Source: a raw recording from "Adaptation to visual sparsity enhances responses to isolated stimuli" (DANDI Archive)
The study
The authors use two-photon microscopy to image genetically targeted neurons of the motion-vision pathways in the optic lobe of living, head-fixed fruit flies viewing light and dark patterns. They ask how these neurons adapt to stimulus sparsity, that is, whether contrast changes are rare and isolated or dense. The optic lobe is built of repeating columns; neighbouring columns serve neighbouring points of the visual field.

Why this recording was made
It is one of many, covering several cell types of the ON (brightening) and OFF (darkening) pathways. Here Mi1 neurons, ON-pathway medulla cells, express GCaMP6f (brighter = more calcium) in a female Drosophila, 2-7 days old (metadata: UASGC6f; R19F01). One plane. Top: fluorescence. Bottom: change from each pixel's median in the clip (grey none, white brighter, black dimmer). One minute (0 to 59.69 s, 195 frames, 4 raw frames averaged in each), starting 10.6 min into a 15 min recording; times assume 13 frames/s, though the file also gives a conflicting rate of 3. Smoothed, background subtracted, fixed contrast. Stimulus identity and timing, and scale, are not recorded. Speckle is photon noise; paired black and white edges may be tissue motion, and faint stripes stray stimulus light. The picture may be rotated or mirrored. It was not chosen for what it shows and may be uneventful.

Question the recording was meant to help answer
How does calcium in Mi1 neurons change, where and when, while the fly views visual stimuli, and does the response depend on how sparse the stimuli are?

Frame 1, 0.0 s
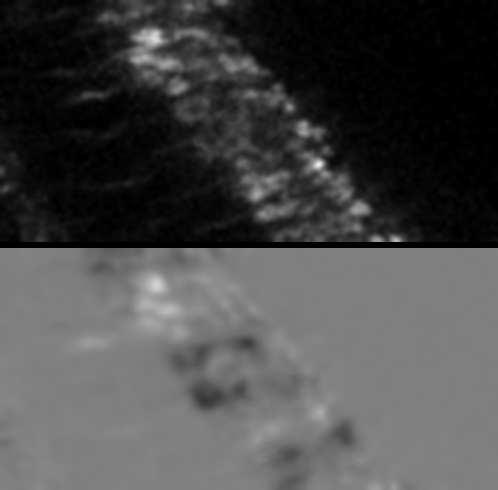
These are Mi1 neurons of the medulla, roughly one per column, so neighbouring Mi1 cells report brightness at neighbouring points in the fly's view. From other work, photoreceptors inhibit L1 lamina neurons when light increases. L1 then releases less glutamate, relieving inhibition of Mi1, which depolarises and excites T4, the direction-selective ON neurons. Calcium enters the Mi1 arbors as they depolarise, and GCaMP6f reports it with a lag. The experiment asks whether this response rescales when contrast changes are rare rather than dense.

Here Mi1 arbors form an oblique band, brightest in clumps along its two margins, with thin neurites running from one margin toward faint arbors at the field's edge. The band probably holds two arbor layers, perhaps M1 and M5, with axons heading to M9-10, but the layer identity is not established.

Calcium is already uneven across columns. Arbors at the upper inner margin sit above their clip median, as does a neurite just beside them, while a mid-band cluster and patches lower down sit below theirs. This mosaic fits columns seeing different local light histories, though the stimulus is unknown. Fine parallel streaks at the outer margin more likely reflect slight tissue movement.

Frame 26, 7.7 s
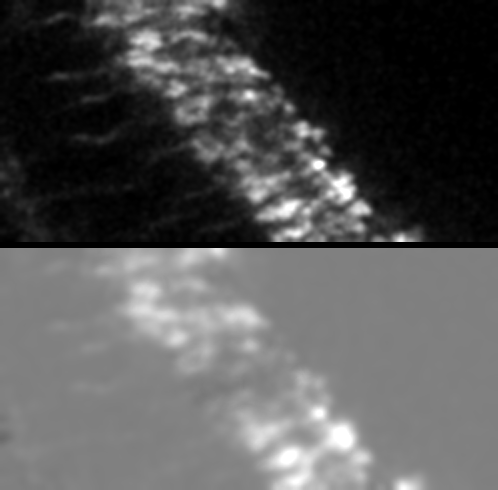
Mi1 neurons across most of the band build up calcium together, on top of an uneven pattern between columns that has held since the start. Through 6.5 s the upper inner columns, and a neurite beside them, stay above their clip median and gain further, while the mid-band cluster stays below its own. The band as a whole is not steady: it swells near 1.5 s, sags near 2.8 s, then climbs irregularly, with a marked step between 6.5 and 6.8 s. By 7.7 s its fluorescence is about twice that at 2.8 s. The lower columns, some previously below median, have risen most, at both inner and outer margins, while the mid-band cluster has only climbed back to around its median or slightly above.

The clumps keep their positions and the background stays dark, so sideways movement or stray light cannot easily explain the rise. Probably a brightening grew or spread over many columns across several seconds, relieving glutamatergic inhibition from L1. The joint rise at both margins suggests that depolarisation admits calcium throughout each arbor. The lasting column pattern suggests a slowly changing scene, though resting differences between cells could contribute. Stimulus sparsity cannot be judged from one event.

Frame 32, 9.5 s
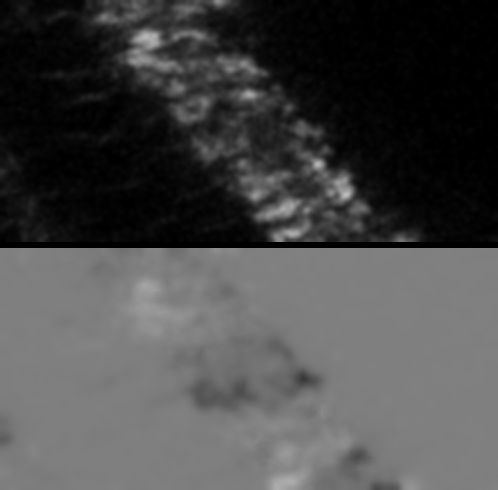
Mi1 neurons keep gaining calcium for about a second, then lose it together. Some lower arbors have nearly levelled off by 7.7 s, while upper and middle ones go on climbing to a band-wide peak at 8.6 s, about a fifth higher. Calcium eases by 8.9 s, then drops steeply by 9.2 s and again by 9.5 s. The thin neurites leaving the band dim too, so the fall extends along the axons as well as through the arbors.

A slow build-up ended by a fast fall in most columns suggests that their drive was withdrawn, rather than that each cell adapted gradually. Probably the scene darkened: L1 then releases more glutamate. In other work, Mi1's ON selectivity depends on both glutamate-gated GluClα and GABA-gated Rdl chloride channels (PMC6845231), so L1 is probably not the only source of inhibition. Calcium entry closes while pumps clear the rest. GCaMP6f's decay smooths this, so the real shut-off was likely faster.

The mid-band cluster dips below its median first, followed by outer-margin patches, while upper inner and lowest inner arbors stay slightly above. Local light or different starting levels could explain that. Positions hold, arguing against sideways movement, though a focus shift is not excluded.

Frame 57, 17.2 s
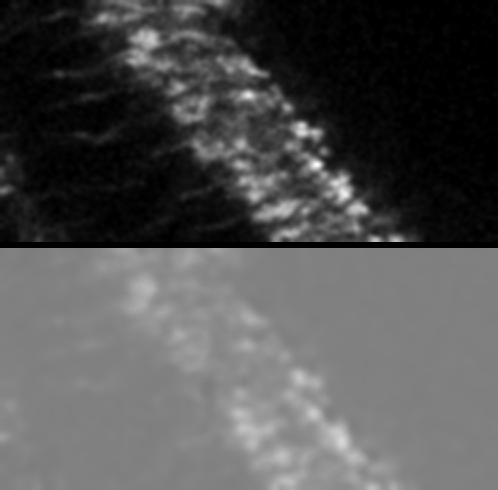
Mi1 neurons now swing repeatedly between high and low calcium, and the columns responding most change from one rise to the next. Upper inner columns and their neurites dominate at 10.8 s, and the lowest columns outlast them by 11.4 s. A broad rise at 14.5 s, strong in upper inner and outer arbors, narrows by 14.8 s to the lowest columns, which stay high past 15 s. At 17.2 s the rise is again broad, strongest in lower and outer arbors. Between these, near 12.3 and 16.0 s, most of the band falls below its median.

Shared swings probably follow brightening and darkening across many columns, with local pattern adding the differences. A focus shift alone would not readily move the strongest response between columns. At 14.8 s inner and outer arbors brighten together at the same lower level, as expected if both belong to the same columnar cells. The mid-band cluster, near its median at 13.5 s while its upper neighbour is low, is not fixed at a low level, which favours changing input.

Neurites and the faint arbors at the field's edge also brighten by 17.2 s, so calcium rises in the probable output region. Frequent swings could mean denser stimulation, but timing is unknown.

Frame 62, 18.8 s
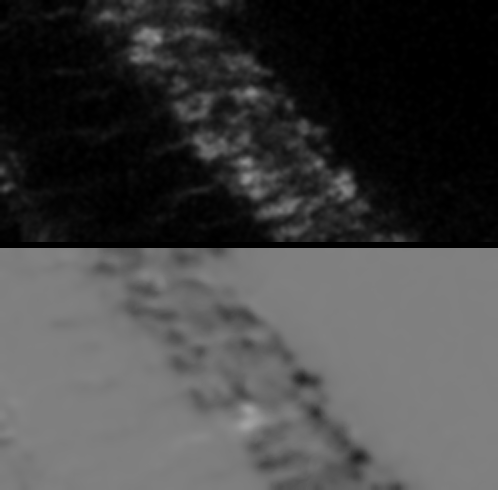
Mi1 columns first diverge and then lose calcium together. Between 17.2 and 17.8 s, the lower inner and outer arbors, a mid-level inner arbor and an upper outer arbor keep gaining calcium. The outer cluster between the two active outer sites is already fading, and the columns in between sit near median. Opposite changes in neighbours argue against one uniform light step and fit a patterned scene, probably with some columns still brightening while others darken.

The fall starts gently by 18.2 s, is steepest by 18.5 s, and leaves most of the band below median at 18.8 s. Renewed L1 inhibition remains the likely cause. The early-fading outer cluster ends among the lowest. One lower inner arbor stays high, and the neurite just beside it brightened with it and remains slightly raised, consistent with one cell retaining drive or clearing calcium later.

Tissue shifts slightly by the end, so some thin dark edges are displacement, but fluorescence itself drops across the band.

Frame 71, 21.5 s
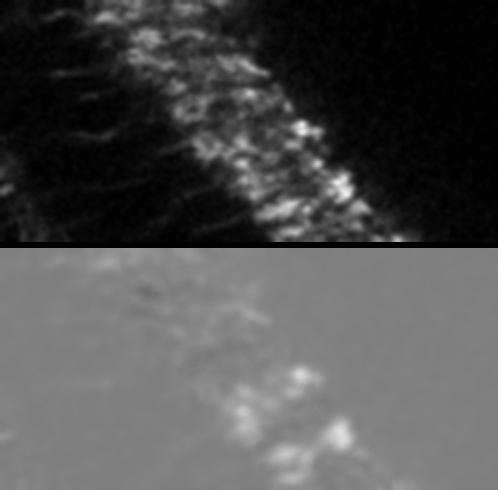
Mi1 neurons go through a brief, widely shared calcium rise, a fast loss, and then a rebound concentrated in a few columns. Calcium recovers slowly from 19.1 to 19.7 s, then jumps by 20.0 s, when many outer arbors pass their median. It is already easing at 20.3 s, falls across the band by 20.6 s, and is slightly lower at 20.9 s. By 21.5 s it is well above median at two inner-margin and two outer-margin sites in the lower band, while upper inner columns stay near or below theirs.

These sites line up as two inner-outer pairs, slanted like the exiting neurites, with a near-median strip between. Probably two columns or small column groups see local brightening while their neighbour does not, and in the lower pair calcium enters both arbor layers of the driven cells.

The lower inner arbor that was spared in the last fall, part of the upper pair, stayed high through both troughs and even brightened between them, which weakens slow clearance as the explanation. Its apparent outer partner was low in both troughs, so the pairing is less certain, and the source could be local calcium, a different cell or a focus difference.

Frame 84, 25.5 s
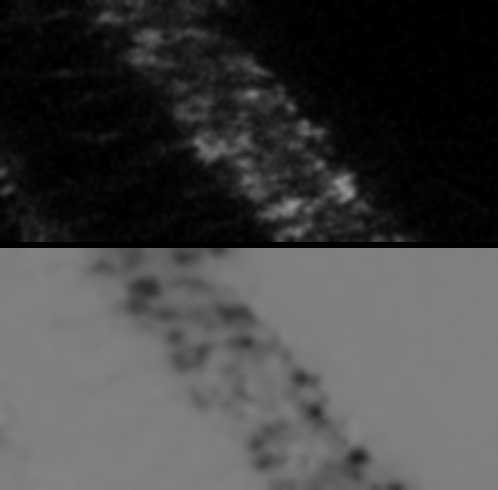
Mi1 neurons pass through two calcium rises with different column patterns, then lose calcium across the band and stay low. By 22.2 s the rise has spread to upper inner and outer arbors while the lowest pair fades; the band dips by 22.5 s and most columns are back near their median by 22.8 s. From 23.1 s a broader rise builds, with the same lower inner-outer pairs high again. Upper-middle columns strengthen to a peak at 24.0 s, again at both margins.

The pairs' return strengthens the idea that each is one column or a small column group, probably brightened again by a changing pattern. The drop between 24.3 and 24.9 s is fast and shared, and calcium is lower still at 25.5 s, so drive was probably withdrawn from most columns, with L1 inhibition sustained. The deepest losses partly mark the brightest arbors, because the change is not normalised.

The lower inner arbor again falls late: it is still raised at 24.6 s and near its median at 24.9 s, while its apparent outer partner is already low, and it drops below its median by 25.5 s. Its calcium is therefore delayed rather than fixed high.

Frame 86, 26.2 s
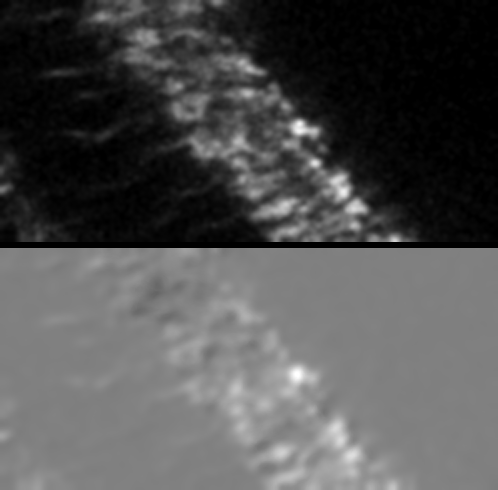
Mi1 neurons come out of their calcium trough in a fast rise that spans most of the band but is strongest in its lower half. By 25.8 s the middle and lower outer arbors have begun to recover while upper columns still sit below median. By 26.2 s nearly all have climbed, and two outer-margin sites that were among the deepest losses are now among the highest. Probably many columns brightened, releasing Mi1 from L1 inhibition. The modest first step may be an onset partway through the averaged frames.

The uppermost inner arbors rise too but remain near or slightly below median, so local input or starting level differs there. Outer arbors gain more than most inner ones, perhaps reflecting more indicator or stronger calcium entry in that layer. Neurites and the faint arbors at the field's edge brighten as well, again placing calcium in the probable output region. Slight tissue displacement adds streaks, especially at the lower inner margin. A sideways shift cannot explain the band-wide gain, though an accompanying focus change could add to it.

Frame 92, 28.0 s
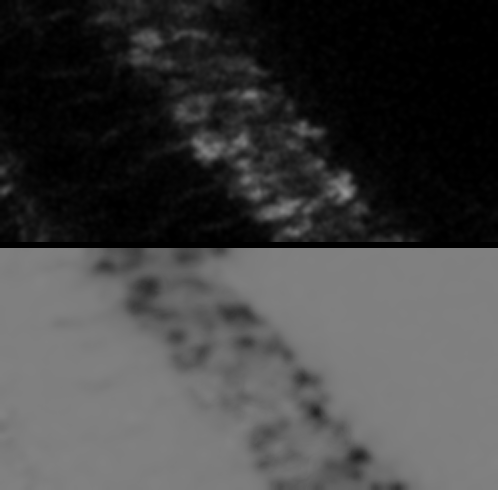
Mi1 neurons concentrate their calcium rise in one lower column or small column group, hold it briefly, then lose calcium across the band. From 26.5 to 27.1 s a lower inner arbor and an outer arbor climb well above the rest, joined by a bright strip crossing the band, while the uppermost inner arbors stay below median. The strip strengthens the case that this pair belongs to the same columnar cells, probably driven by a local brightening on top of a broader one.

The steepest drop comes between 27.1 and 27.4 s, and calcium keeps falling until nearly every arbor is below median at 28.0 s, with the neurites dimmer too. Renewed L1 inhibition, with GCaMP6f's slow decay, probably explains this. The pair crosses its median last, but it also started highest, so this needs no prolonged drive. Here both arbors lag together, unlike earlier falls, while a small outer site beside them is already low at 27.4 s, which favours column-specific input.

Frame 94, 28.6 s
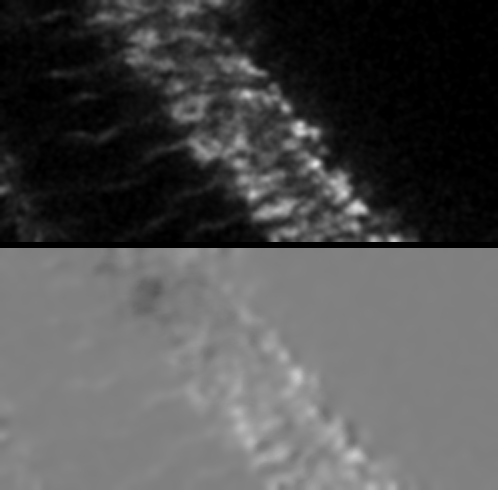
Mi1 neurons leave their trough in a calcium rise shared by most of the band, gentle at first and steep by the end. At 28.3 s the middle and lower outer arbors have lost much of their deficit and a lower inner site has just passed its median, while upper columns remain low. By 28.6 s a chain of outer arbors and the lower inner arbors are above median, and the exiting neurites brighten too, so calcium again rises along the axons.

Probably many columns brightened and L1 inhibition lifted. The lower pair that dominated at 27.1 s no longer stands out, which fits a broader or differently patterned input. An upper inner arbor recovers but stays below median, as similar arbors did at 26.2 s, hinting at weaker local drive or a lower starting level.

Dark rims outside the lower outer arbors suggest a slight inward tissue shift, which sharpens the local contrast but cannot explain the band-wide gain in fluorescence.

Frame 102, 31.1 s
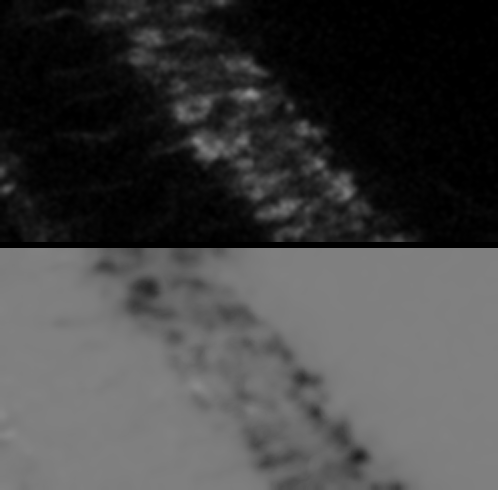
Mi1 neurons let their calcium sag, raise it again with a different column pattern, then lose it across the band. Upper inner arbors dip further at 28.9 s while lower ones stay high, then by 29.2 s the whole band has sagged, the lower arbors least. Opposing levels along the band fit patterned input, not one uniform light step.

Calcium is recovering by 29.5 s, and by 29.8 s a ring-shaped inner arbor midway along the band and an outer arbor near its level brighten sharply, while the lower arbors regain strength. Probably local brightening drove that middle column, and the faint arbors at the field's edge brighten too. The pattern holds through 30.2 s, with the uppermost inner arbors still only near median.

Between 30.2 and 30.8 s calcium falls steeply, and it is lower again at 31.1 s, consistent with renewed L1 inhibition. The ring-shaped arbor and a strip linking it to the outer arbor are briefly spared at 30.5 s, suggesting shared columnar cells. Middle inner arbors end near or modestly below median while outer ones lose most, partly because they started brighter.

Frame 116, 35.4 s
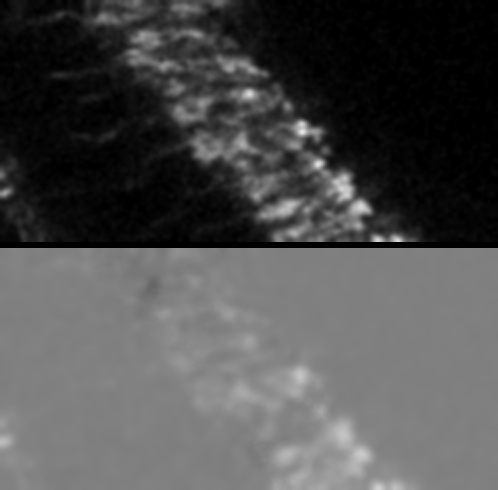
Mi1 neurons run through a brief calcium rise, a trough deepest near 32.9 s, a short rebound, and a stepwise recovery that favours the lower columns. By 31.7 s middle and lower arbors have risen at both margins, while upper inner ones stay below median. Nearly the whole band is low again at 32.6 s, probably because L1 inhibition returned, although a mid-level inner arbor keeps calcium near its median at 33.2 s.

By 33.5 s middle and outer arbors have rebounded, before the tissue moves. At 33.8-34.2 s the tissue shifts abruptly, so median comparisons are unreliable there, but the same clusters stay bright at their displaced positions. Once it is back at 34.5 s calcium has fallen again. It is near median by 34.8 s and climbs by 35.4 s, most in lower inner and outer arbors. The faint arbors at the field's edge brighten too.

One upper inner arbor has stayed at or below median through every rise since about 26 s, despite being high early on. A neurite near it dimmed in parallel, which suggests that calcium in that column really fell. Weaker local brightening or adaptation could explain it; these frames cannot separate them.

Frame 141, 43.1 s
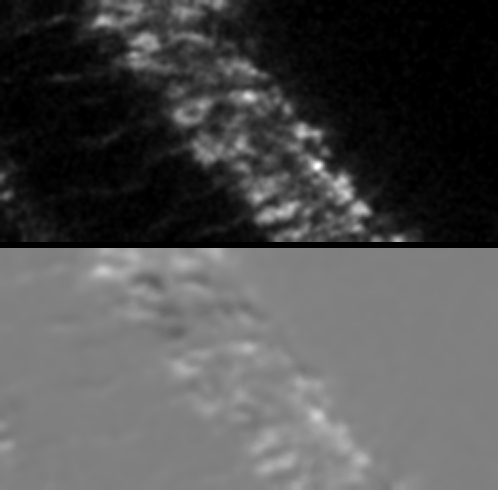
Mi1 neurons keep cycling between shared high and low calcium, with a different set of columns leading each rise. The current rise peaks across the band at 35.7 s, upper inner arbors included, and collapses by 36.6 s, most deeply in the outer arbors, probably under renewed L1 inhibition. Brief rises at 37.2 and 37.8 s favour upper and middle columns over the lower inner arbors, before a dip near 38.5 s.

From 38.8 to 40.3 s calcium stays up, but the leading outer arbor changes: one that is among the highest at 38.8 s fades while its lower neighbour climbs to a peak at 40.3 s. That neighbour is still raised at 40.6 s, when most of the band is falling, and is low by 41.2 s. This succession fits a local brightening that moved or spread between columns. The band is lowest near 41.2 s and recovers by 43.1 s, mostly in middle and lower columns.

The persistently low upper inner arbor exceeds its median at 35.7 and 37.8 s, so it remains responsive. Slow tissue displacement now adds bright and dark edges that exaggerate its dimness. The faint arbors at the field's edge brighten with the 35.7 s peak and mostly fall in the troughs.

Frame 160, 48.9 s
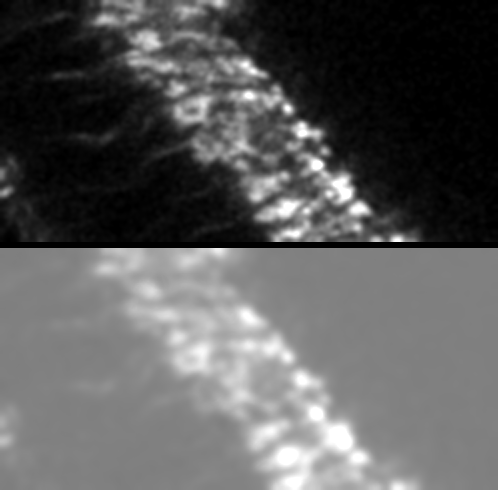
Mi1 neurons run through a fast series of shared calcium swings, then build the broadest rise so far, nearing the peak of the first large one. Calcium sags at 44.0 s, jumps in most columns by 44.3-44.6 s, and peaks twice more at 45.5 and 46.5 s, about a second apart, with low points near 44.9, 45.8 and 47.1 s. The ring-shaped and outer arbors swing strongly, while a lower-middle inner arbor never clearly exceeds its median, so local drive differs. Lower columns and an upper-middle outer arbor lead at 47.7-48.0 s, and by 48.9 s almost the whole band is high at both margins.

Probably brightness changed about once a second across many columns, and then a strong or prolonged brightening released Mi1 from L1 inhibition for longer. The inner cluster just below the ring-shaped arbor gains little, so drive or calcium entry still differs locally.

The upper inner arbor that had long been low is now about half above its median. Neurites brighten, and the faint arbors at the field's edge go from mostly low at 47.1 s to clearly raised, which supports calcium in the output region. Without stimulus timing, this larger response cannot be attributed to sparsity.

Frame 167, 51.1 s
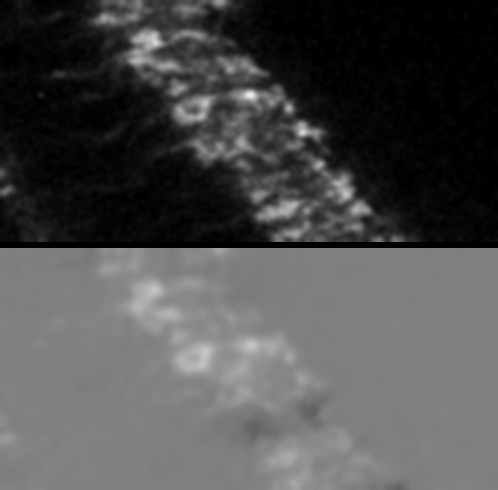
Mi1 neurons hold their calcium high for well over a second, then lose it column by column rather than all at once. Many middle and outer arbors gain a little more up to 49.5 s. By 49.8 s the lower outer arbors are easing, and by 50.5 s a lower-middle inner arbor and the outer arbor across the band from it have faded markedly, while an upper inner cluster reaches its peak. The fall then becomes band-wide and steep through 50.8 and 51.1 s, and neurites and the faint arbors at the field's edge dim too.

The early-fading pair ends below median, with columns on both sides still above it. Its slant matches that of the exiting neurites, so it probably belongs to one column or a small column group that lost its drive first, perhaps as a dark element reached its part of the view and L1 inhibition returned. The ring-shaped and upper inner arbors remain raised at 51.1 s. Opposite changes along the band favour patterned input over uniform adaptation.

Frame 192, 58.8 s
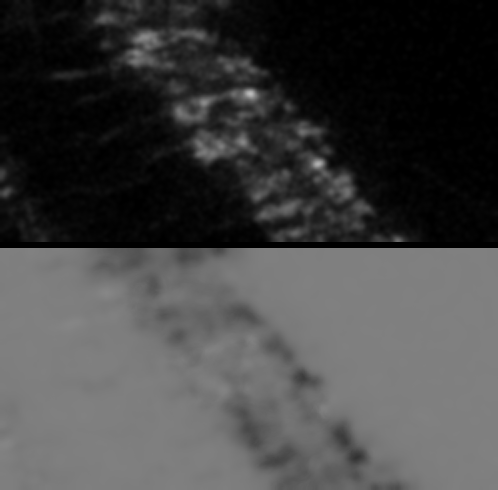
Mi1 neurons rebound several times, each time less, then stay low longest in the lower columns before rising and falling again. Shared rises peak at 51.4, 52.6, 54.2 and 55.1 s, with most of the band lower between them. The ring-shaped arbor and its outer partner stay slightly above median at 52.0 and 53.2 s. The early-fading pair follows each swing but only about regains its median at the peaks and is deeply low between them, so it keeps responding from a lower level. Probably many columns shared repeated brightening, on top of weaker local drive to that pair.

Nearly all the band is low at 55.7 s. Middle columns recover from 56.3 s, while the lowest stay deep in deficit until 57.2 s. Along the outer margin the rise passes downward: an upper-middle arbor peaks at 56.9 s, the next cluster at 57.5 s, and the outer arbor of the early-fading pair stays high through 58.2 s as those above fade. This succession fits a bright feature moving or spreading across neighbouring columns.

The pair's inner arbor rises too but stays slightly below its median, so its two sides differ. Calcium is low again by 58.8 s, except that the outer arbor, having peaked late, is only slightly below median between dimmer neighbours.

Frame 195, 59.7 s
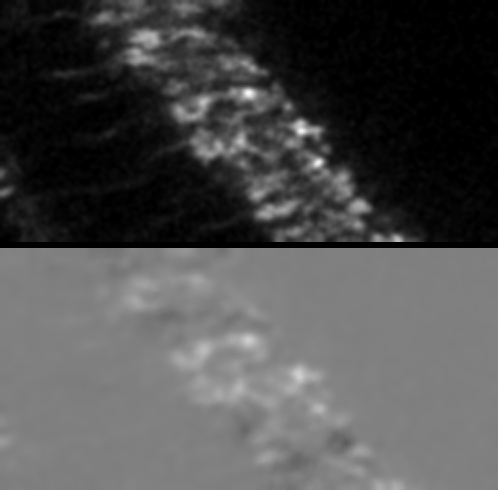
Mi1 neurons leave their last trough slowly at first, then raise calcium steeply across most of the band as the clip ends. From 59.1 to 59.4 s, middle inner arbors edge above median while upper and lower columns stay low. By 59.7 s the ring-shaped arbor, the strip running from it across the band, outer arbors and upper inner arbors have all climbed. One lower outer arbor and a lower-middle inner arbor recover only to slightly below median.

Probably L1 inhibition lifted first from middle columns, then from many more as brightening spread or strengthened. The inner cluster just below the ring is among the early risers, but it again reaches only about a fifth above its median, as at 48.9 s, so its calcium swings stay small whichever columns lead. The faint arbors at the field's edge recover to around their median, consistent with calcium in the output region.

Over the minute, Mi1 calcium shows repeated, column-varying swings, but without stimulus timing their dependence on sparsity remains unresolved.

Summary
Mi1 neurons carry local brightening signals from the lamina to T4. From other work, light reduces L1's glutamate release, which helps free Mi1 from inhibition, alongside GABA-gated channels (PMC6845231); it depolarises and calcium enters its arbors. Here the arbors form an oblique band, probably two layers, with neurites leading to faint arbors at the field's edge. Early on, upper inner columns were high and a mid-band cluster low (0.0 s). Calcium then climbed irregularly from 2.8 s, peaked at 8.6 s and collapsed by 9.5 s. Irregular swings followed, mostly one to three seconds apart, with band-wide troughs at 18.8, 28.0, 32.9, 41.2, 47.1, 54.8 and 58.8 s, among others. Falls were often steep and shared, while the leading columns changed between rises: lower ones at 21.5 and 27.1 s, a middle one at 29.8 s. The broadest rise (48.6-50.5 s) ended column by column, followed by four shrinking rebounds (51.4-55.1 s). The clip closed during another rise, strongest in middle columns (59.7 s). Changing local brightness, with inhibition lifting and returning, probably drove this.

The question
The movie answers this partly. It shows when and where Mi1 calcium changes: a persistent column pattern at first, then repeated swings across the band, with shared losses (18.8, 28.0 s) and rises whose distribution differs (43.1 versus 59.7 s). Opposite changes in neighbouring columns (17.8, 50.5 s), and peaks passing between adjacent outer arbors (38.8-40.3, 56.9-58.2 s), fit patterned or moving input better than uniform steps. Inner and outer arbors, and sometimes a neurite, vary together within slanted strips, as expected of columns.

It does not answer the sparsity question. Stimulus identity and timing are missing, so neither the opening nor the later swings can be called sparse or dense. Another Mi1 recording in the set shows separate rises from a flat baseline, whereas calcium here rarely settles, but the stimuli are unknown in both. The shared swings also tend to accompany sideways tissue shifts of about a pixel, so fly movement or focus may contribute. The falls are no faster than in that other recording, which is compatible with calcium clearance.

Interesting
1. One lower inner arbor stayed high at 18.8 s and through the 20.6-20.9 s trough, with its neurite brightening alongside it at 17.8 s, while candidate outer partners were low. Later (from 43 s) it varied with the outer arbor across the band. Calcium may be handled separately in the two arbor layers of one cell, but they could be different cells. Confidence is low. Sparse single-cell labelling with imaging of both layers would test it.

2. An outer arbor fading by 50.5 s only about regained its median in the rebounds of 51.4-54.2 s, was low from 55.4 to 56.6 s, then was among the brightest at 57.5-58.2 s. A period of weak drive might enhance the next ON response. I am fairly confident of the sequence, but not of enhancement, since a strong local brightening passing along the outer margin would suffice. Varying dark duration before a fixed flash, with and without blocking L1 output, would test it.

3. An upper inner arbor, high through about 11 s, did not exceed its median in the rises from 26 to 35.4 s, passed it at 35.7 s and was about half above it at 48.9 s. A neurite near it fell in parallel and the change survives correction for sideways movement, so a real calcium change is likely. Slow local adaptation or weaker input could explain it. Repeating identical flashes while imaging a volume with a calcium-insensitive reference fluorophore would separate these and exclude focus.

